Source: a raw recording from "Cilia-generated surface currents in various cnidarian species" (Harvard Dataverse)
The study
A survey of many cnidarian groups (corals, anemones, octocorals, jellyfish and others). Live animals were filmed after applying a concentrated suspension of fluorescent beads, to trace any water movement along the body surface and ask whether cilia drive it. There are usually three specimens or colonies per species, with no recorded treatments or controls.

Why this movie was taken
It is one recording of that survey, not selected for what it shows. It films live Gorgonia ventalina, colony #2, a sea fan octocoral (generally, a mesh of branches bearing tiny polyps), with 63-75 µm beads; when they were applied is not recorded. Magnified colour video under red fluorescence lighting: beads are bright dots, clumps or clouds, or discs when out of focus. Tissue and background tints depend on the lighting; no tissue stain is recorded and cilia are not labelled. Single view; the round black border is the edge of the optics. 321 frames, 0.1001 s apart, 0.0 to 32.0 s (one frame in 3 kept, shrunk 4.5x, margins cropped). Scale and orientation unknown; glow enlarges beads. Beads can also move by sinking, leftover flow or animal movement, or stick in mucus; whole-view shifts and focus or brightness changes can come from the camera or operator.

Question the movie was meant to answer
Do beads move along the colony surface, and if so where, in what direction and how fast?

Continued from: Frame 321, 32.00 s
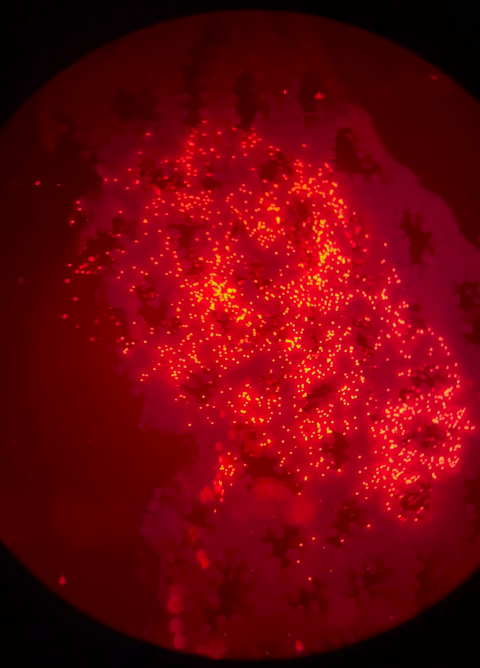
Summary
A sea fan exposes many small, linked polyps to current passing through a branching mesh; extended polyps intercept food. Here blunt knobs, probably withdrawn polyps, line the openings and show no visible extension or contraction. From the first frame the water over the colony drifts and sloshes as one body, about 1.6 swings a second, in step over tissue and open water; the swing shrinks steadily to roughly a sixth of its starting width and is not renewed by the pipette. The pipette arrives near 6.4 s and releases tracer between about 9 and 14 s, each jet slowing within tenths of a second. Sharp beads then slow over the branches between about 15 and 20 s and swing only as much as the mesh itself, while beads over openings keep moving and thin out. This is best read as settling onto tissue and sinking through the mesh. From 19 to 32 s free beads circle slowly past a nearly motionless deposit. Epidermal cilia could still move a thin layer of water, but nothing seen requires them.

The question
The movie answers this largely in the negative at this resolution. Beads move past the colony in free water: at nearly a fifth of the view's width in 4 s before injection, and at about a seventh afterwards, in a slow turn that ignores branches and polyp rows. Along the surface itself no transport is seen. From 23 s, beads over branches typically shift about a tenth of their apparent width in 4 s, with no common direction. In ciliated black corals, water near the surface averages roughly 270-340 µm/s (PMC13319206), which would be four or five bead diameters each second. Another colony filmed the same way gives the same pattern, with beads still on branches and fewer over openings. Absolute speed is unavailable without a scale, and beads of 63-75 µm may be too heavy, or too firmly held by mucus, to report a weak ciliary layer. The 9-15 s frames mainly show jets and sloshing.

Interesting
First, tracer sorts itself by the mesh. Relative to the branches, sharp beads over openings fall from slightly denser at 15 s to about half as dense at 32 s, and some openings end ringed by beads. In still water a sea fan seems to catch sinking particles on its branches and polyp mounds and let the rest through. Confidence is fairly high for the pattern and moderate for settling as its cause; a side view or focal stack would confirm it.

Second, the settled beads stay put for at least 10 s. Either outer cilia are absent, idle or too weak here, or mucus and bead weight hold the beads. Confidence in the stillness is high, in its cause low; smaller, neutrally buoyant beads close to the surface, mucus staining and dead tissue as a control would separate these.

Third, the probable polyps line the mesh openings, where through-flow would deliver food, yet show no response to repeated jets or to beads lodging beside them. They may already be withdrawn, or insensitive to this stimulus. I am fairly sure of the absent visible response, not its cause; repeat with expanded polyps, and compare plain water with food extract.

